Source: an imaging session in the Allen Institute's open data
# A resting visual cortex rebounds when the picture goes away

A grating appeared in front of this mouse every 0.7 seconds for 27 minutes. Just before each appearance, activity climbed steeply across two visual areas and at every depth imaged. When a grating failed to arrive, the cortex became more active than it had been with the grating on the screen. It looked like a circuit that had learned the beat and noticed when it was broken.

Most of the evidence points to something simpler. The climb was a rebound, timed from the end of the previous grating, and it nearly vanished whenever the mouse roused itself. The cells that filled the long gaps were largely those with no preference for the missing grating. This animal sat almost motionless for 55 minutes, so the session shows how much apparent anticipation a resting cortex can produce.

## The circuit and the experiment

Primary visual cortex (V1) receives the retina's signals through the thalamus and exchanges them with its neighbour, the lateromedial area (LM). Many neurons in both prefer edges of one orientation. Theories of predictive processing propose that such circuits also forecast their input and signal departures from the forecast. This experiment asks whether they forecast when a stimulus will come.

The mouse was a 20-week-old female, head-fixed on a wheel, with no task. Her neurons, excitatory and inhibitory alike, carried the calcium indicator jGCaMP8s concentrated in their cell bodies. Two-photon imaging followed 1,171 cells in V1 and 834 in LM, 9.5 times a second, at about 70, 200, 320 and 400 µm below the surface. These depths run from roughly layer 1 to layer 4 or upper layer 5. Activity is given as percentage change in fluorescence from a slowly moving baseline (ΔF/F), an indirect measure of firing.

In the main, steady block, one drifting grating was shown for 0.37 s, followed by a blank gap of 0.33 s. Occasionally the gap was 0.13, 0.48 or 1 s, or a grating was omitted, 35 times each. Mixed blocks before and after kept the rhythm but used 14 directions of motion. An irregular block kept the grating but varied the gaps. The session also held a fast stream of gratings, replayed visual flow, a film of moving stripes and small patches for mapping receptive fields. Stimulus-specific activity began about 0.1 s after onset both early and late in the session, so the timings below do not come from a slipping clock.

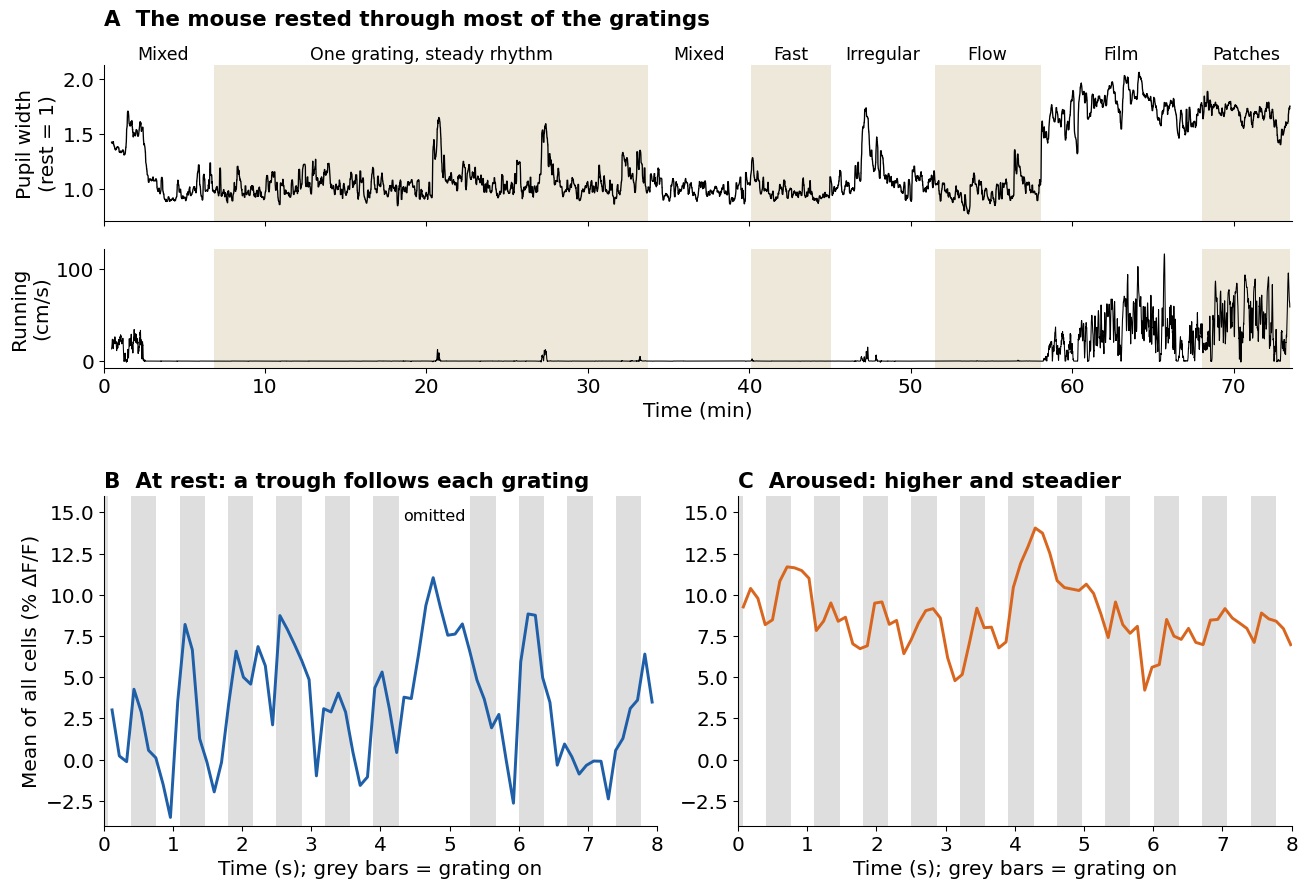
The mouse ran for the first two minutes and then settled. She moved during only 3% of the next 55 minutes, with a small pupil and her eye open to about 70% of its earlier height. Here "rest" means still with a small pupil. "Aroused" means moving with a wide pupil, typically 1.5 times its resting width. She may have been drowsy, although nothing recorded here can establish sleep. Eleven seconds into the film she began to run, and she kept moving for 91% of the remaining time.

## The end of a grating starts a trough and a rebound

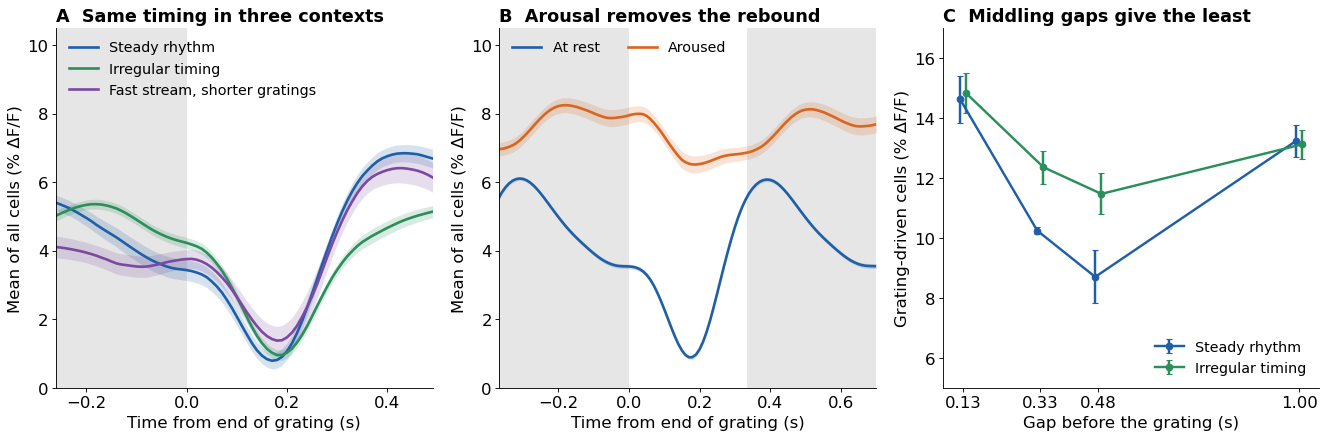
At rest, mean activity stood at 3.6% when a grating ended. It fell to 0.9% within 0.17 s and then rose to 6.1%. The rise was half complete at 0.27 s, before the next grating appeared at 0.33 s. From the trough to the moment that grating was due, the population gained 4.3 percentage points, and it rose after 96% of 1,894 gratings. Fully 82% of cells rose reliably, between 66% and 87% at each depth in each area.

A forecast should depend on the schedule, and the timing of this rise hardly did (panel A). In the irregular block, where the next onset could not be known, it was half complete at 0.28 s, although it was smaller, at 2.8 points, and did little more than restore the earlier level. In the fast stream, gratings were 0.1 s shorter and normally had no gaps between them. When a 0.27 s blank interrupted that stream, the rise was again half complete at 0.28 s, too soon to be a response to the next grating. The cells were keeping time from the disappearance of the stimulus, and the standard gap happened to match their delay.

The wheel, eyelid and eye position showed almost no movement locked to the gratings. The rise was also larger in the uncorrected fluorescence of cell bodies than in the tissue around them, 3.0% against 1.9%. That background may still inflate the count of weakly participating cells, but 58% of all cells rose reliably by more than two points.

Other work offers a likely mechanism. Visual stimuli can set off 3–5 Hz swings of membrane potential in mouse V1 (Einstein and colleagues, 2017), and such rhythms have been tied to the loop between cortex and thalamus (Nestvogel and McCormick, 2022). A sudden loss of drive could let that loop fall quiet and then fire together on recovery. The trough and rebound would be one such cycle. This is an inference: the thalamus was not recorded, and the imaging was too slow to resolve the rhythm well.

## Arousal removes the rebound

The few aroused moments provide a natural experiment, because the screen carried on unchanged (panel B). In the steady block the rebound shrank from 4.3 points at rest to 0.35 across 77 aroused gratings. No shift of the arousal record in time produced so large a difference. The collapse repeated in the opening mixed block, from 5.2 to 0.7 points, and in the irregular block, from 2.8 to zero. Aroused cells were more active overall, and their activity peaked during the grating, as one expects of visual neurons.

Activity still dropped after each grating in the aroused mouse, so part of the trough is simply the end of a visual response. It was the rapid collective recovery that needed rest, and it followed movement more closely than pupil size. Modest pupil widening without movement did little, leaving a rebound of 3.3 points or more. Small fidgets with a narrow pupil halved it, to 2.2 points, and full arousal all but abolished it.

Cells also became more independent. The mean correlation between two cells' fluctuations from one grating to the next fell from 0.060 to 0.017 in the steady block, though only from 0.060 to 0.047 in the opening block. Acetylcholine and noradrenaline are known to move thalamus and cortex out of synchronous activity, and they are the probable cause here.

## Long gaps are filled by cells the grating does not drive

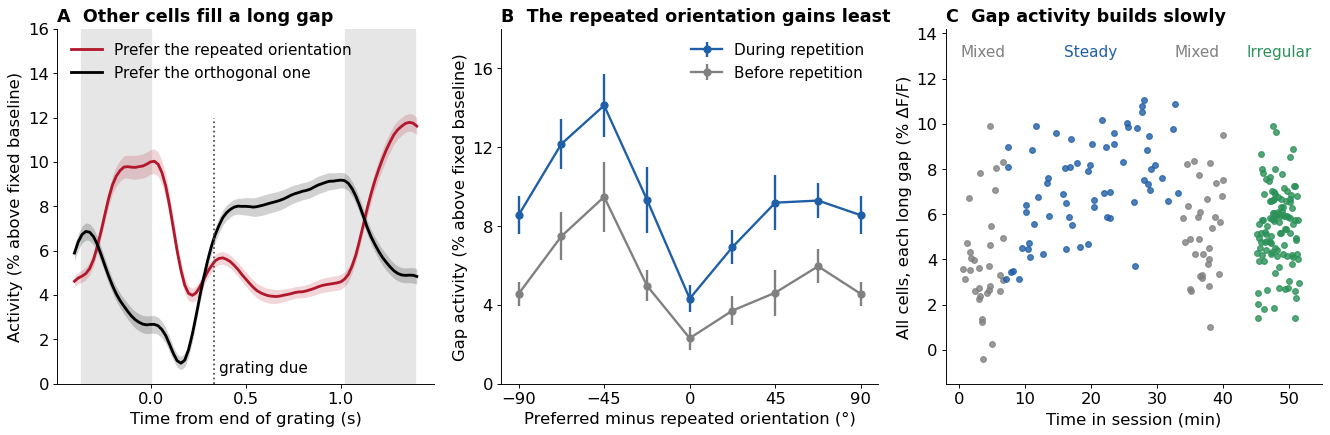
When the screen stayed blank for a second, the rebound ran on into a plateau. Across 66 such gaps in the steady block, activity in the second half of the gap averaged 7.2%, against 4.1% during the preceding grating. In all, 46% of cells were reliably more active in the gap, and 15% were more active during the grating. The population's excess was slight in the irregular block, 5.4% against 5.1%, and absent in the mixed blocks.

If the cortex were replaying the missing stimulus, the cells tuned to it should have led. Instead they fell away (panel A). The opening block identified about 1,100 orientation-tuned cells before the repetition began. Their levels are given against a fixed baseline, because a moving one absorbs sustained activity. The 177 tuned closest to the repeated orientation dropped from 9.7% during the grating to 4.3% in the gap. The 140 tuned at right angles to it climbed from 3.0% to 8.6%. Cells with no clear orientation preference rose too, by about four points.

Every orientation group was more active in long gaps during repetition than before it, but the cells tuned to the repeated grating gained least, two points against four in the orthogonal cells (panel B). Firing inferred from the calcium signals agreed, rising by about half in the first group and doubling in the second. The dip at the repeated orientation and the hump beside it were partly there beforehand, as a bias of this sample of cells.

Taking broader groups, cells preferring roughly orthogonal edges had more inferred firing than those preferring roughly the repeated edge in 79% of gaps, compared with 53% before repetition. The surrounding tissue showed little of this difference. It appeared in 95% of long gaps in the irregular block, but also in 84% in the second mixed block, after repetition had stopped, so it may be a lasting after-effect. A single grating in the mixed blocks did not produce it. There, the cells that had just been driven stayed slightly brighter, as lingering calcium would predict.

The probable mechanism is release from inhibition. A grating drives one set of cells and holds down many others, which recover when it stops. Adaptation of the driven cells may add to the imbalance, although only one orientation was repeated, so this could not be tested. Cell by cell, the pattern in the steady block's gaps resembled those in the later irregular and mixed blocks (correlations 0.75 and 0.68) more than that in the opening block (0.41). It depended little on the sequence being shown.

## The plateau grows over half an hour

One result resists so simple an account. Activity in long gaps rose from about 6.0% in the first third of the steady block to 8.5% in the last (panel C; rank correlation with time 0.52). Most of the growth was in V1, from 6.7% to 10.5%, while LM went from 4.9% to 5.9%. The trend held among resting gaps alone and after allowing for pupil size and eyelid opening. Gap activity then fell back to 5.3% in the second mixed block and 5.4% in the irregular block. The plateau was therefore largest when both the grating and its timing were predictable.

A slowly learned expectation could do this, but there are reasons for doubt. The imbalance between orientations did not deepen as the plateau grew, and the rebound did not strengthen. Responses to ordinary gratings also rose, by about 16%, which suggests a general gain in excitability. The growth was only marginally reliable in uncorrected fluorescence measured from the trough. The irregular block also delivered 40% fewer gratings per second, so it should adapt the circuit less. My guess is a slow adjustment of excitability under prolonged suppression. One pass through the blocks cannot separate that from learning.

## An early grating is amplified, surprising or not

Recovery from adaptation predicts that longer gaps give larger responses. The 400 cells clearly driven by the repeated grating did something else (panel C of the second figure). They reached 14.6% after the shortest gap, 10.2% after the standard gap, 8.7% after 0.48 s and 13.2% after one second. The early grating thus evoked about 1.4 times the standard activity. Leftover calcium explains little of this: when no grating came, the same cells differed by less than one point between those two moments.

Surprise explains it poorly too. In the irregular block, where those gaps were unremarkable, the shortest gave 14.8% and the one-second gap 13.1%, much the same values. Only two of 2,005 cells showed an effect of gap length that differed reliably between the blocks, although 33 to 63 trials per rare gap would miss small effects. The blocks did differ at the middling gaps, where the irregular block gave more, 12.4% and 11.5%, so its early grating was amplified only 1.2 times. Some suppression of gratings arriving near the usual time therefore remains possible.

The rebound offers an explanation for the U shape. Input from an early grating reaches the cortex just as the network is surging out of its trough. Input after a middling gap arrives once that surge is spent, and after a full second the cells have recovered. On this reading, the circuit's own dynamics make it sensitive to intervals without storing an expected one. The early grating also began exactly one drift cycle after the previous one, so the position of its stripes may contribute.

## Arousal shifts activity towards the deep cells

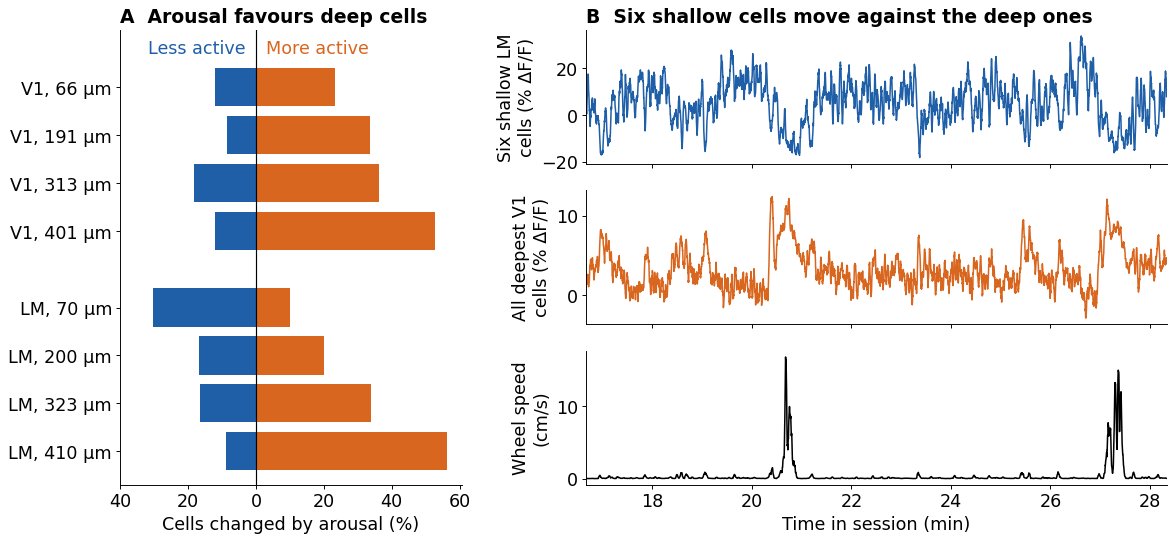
Arousal did not lift all cells equally. In V1 it reliably raised activity in 23%, 34%, 36% and 53% of cells, from the shallowest depth to the deepest. In LM the gradient was steeper: 10%, 20%, 34% and 56%. The top of LM was the only place where suppression won, with 30% of cells becoming less active. These figures rest on about 100 seconds of arousal, during which shifts of the focal plane were not measured, but the opening run changed individual cells in a similar way (correlation 0.56).

The same division was present while the mouse rested. Apart from the average stimulus response, the largest shared fluctuation moved 98% of cells in the same direction and accounted for 5.9% of their variance. The second, at 3.6%, set the deepest cells against the shallow ones, chiefly those of LM, and the cells it raised tended to be those raised by arousal (rank correlation 0.52). Rest probably contains many small, incomplete arousals that the pupil barely reports.

Six cells near the surface of LM showed this most sharply. Although spread over nearly 300 µm, they rose and fell together, with a mean pairwise correlation of 0.59 against 0.07 for that depth as a whole. Removing the average stimulus response left the correlation at 0.58. Their rebound was 13 points, three times the population's. During aroused bouts their uncorrected fluorescence fell by about 4–15%, while the tissue around them changed by less than 0.4%. Even at rest their slow swings, lasting a second or more, ran against the deepest cells of V1 (correlation −0.33, or −0.18 with small fidgets excluded). Those cells lie in a separate field of view, so light leaking between depths cannot be the cause.

Layer 1 neurons are almost all inhibitory, and some subtypes of neurogliaform cell are known to fire most in synchronised, stationary states (Bugeon and colleagues, 2022). The six could be such a network, but that is a guess. They were singled out for their correlation, and several looked unusually bright and solid, which can indicate unhealthy cells or cells grazed by the focal plane. They stayed dim while the mouse ran during the film, although they had already been fading before it began.

## The resting cortex still sees well

For all this shared activity, the cells described the stimulus precisely. In the mixed blocks 85% distinguished among the 14 directions. On held-out trials, where chance was 7%, ten randomly chosen cells identified the direction 26% of the time. Thirty cells reached 50%, 100 reached 79%, 300 reached 94% and the whole population reached 99.5%. Fifty of the deepest cells scored 75% in V1 and 72% in LM, and fifty from the middle depths 55–65%. Fifty of the shallowest scored only 32% and 18%, as expected of broadly tuned interneurons, although their weaker signals may contribute.

Arousal was not required for a good code. With 100 cells and equal numbers of trials, accuracy in the opening block was 69% during arousal and 57% at rest. Half an hour later it was 78% at rest. That later rest also had a weaker rebound, 3.2 points against 5.2, but accuracy within it did not follow the rebound's size, so the cause of the improvement is unknown. The animal's state was easy to read as well: 30 random cells ranked an aroused moment above a resting one 97% of the time, in bouts not used for training.

## What this adds

Two recent studies examined ramps between repeated stimuli in mouse visual cortex. In one, firing ramped straight through an omitted image with no distinct response at its expected time, which the authors attributed to rebound together with temporal expectation (Science Advances, 2025; PMC12094227). In the other, unexpected timings evoked nearly the same responses in regular and irregular sequences, arguing against prediction (Science Advances, 2026; PMC13496207).

This session, in one mouse, fits both observations and separates the activity between stimuli into two parts. A fast, nearly universal rebound is timed from the end of the stimulus and depends on rest. A slower plateau is carried mostly by cells that the repeated grating does not drive. Only the plateau's greater size and gradual growth under a steady rhythm, and the weaker responses near the usual interval, leave room for a learned expectation. The same gratings shown to a mouse that ran throughout might give a very different picture of what visual cortex does while it waits.

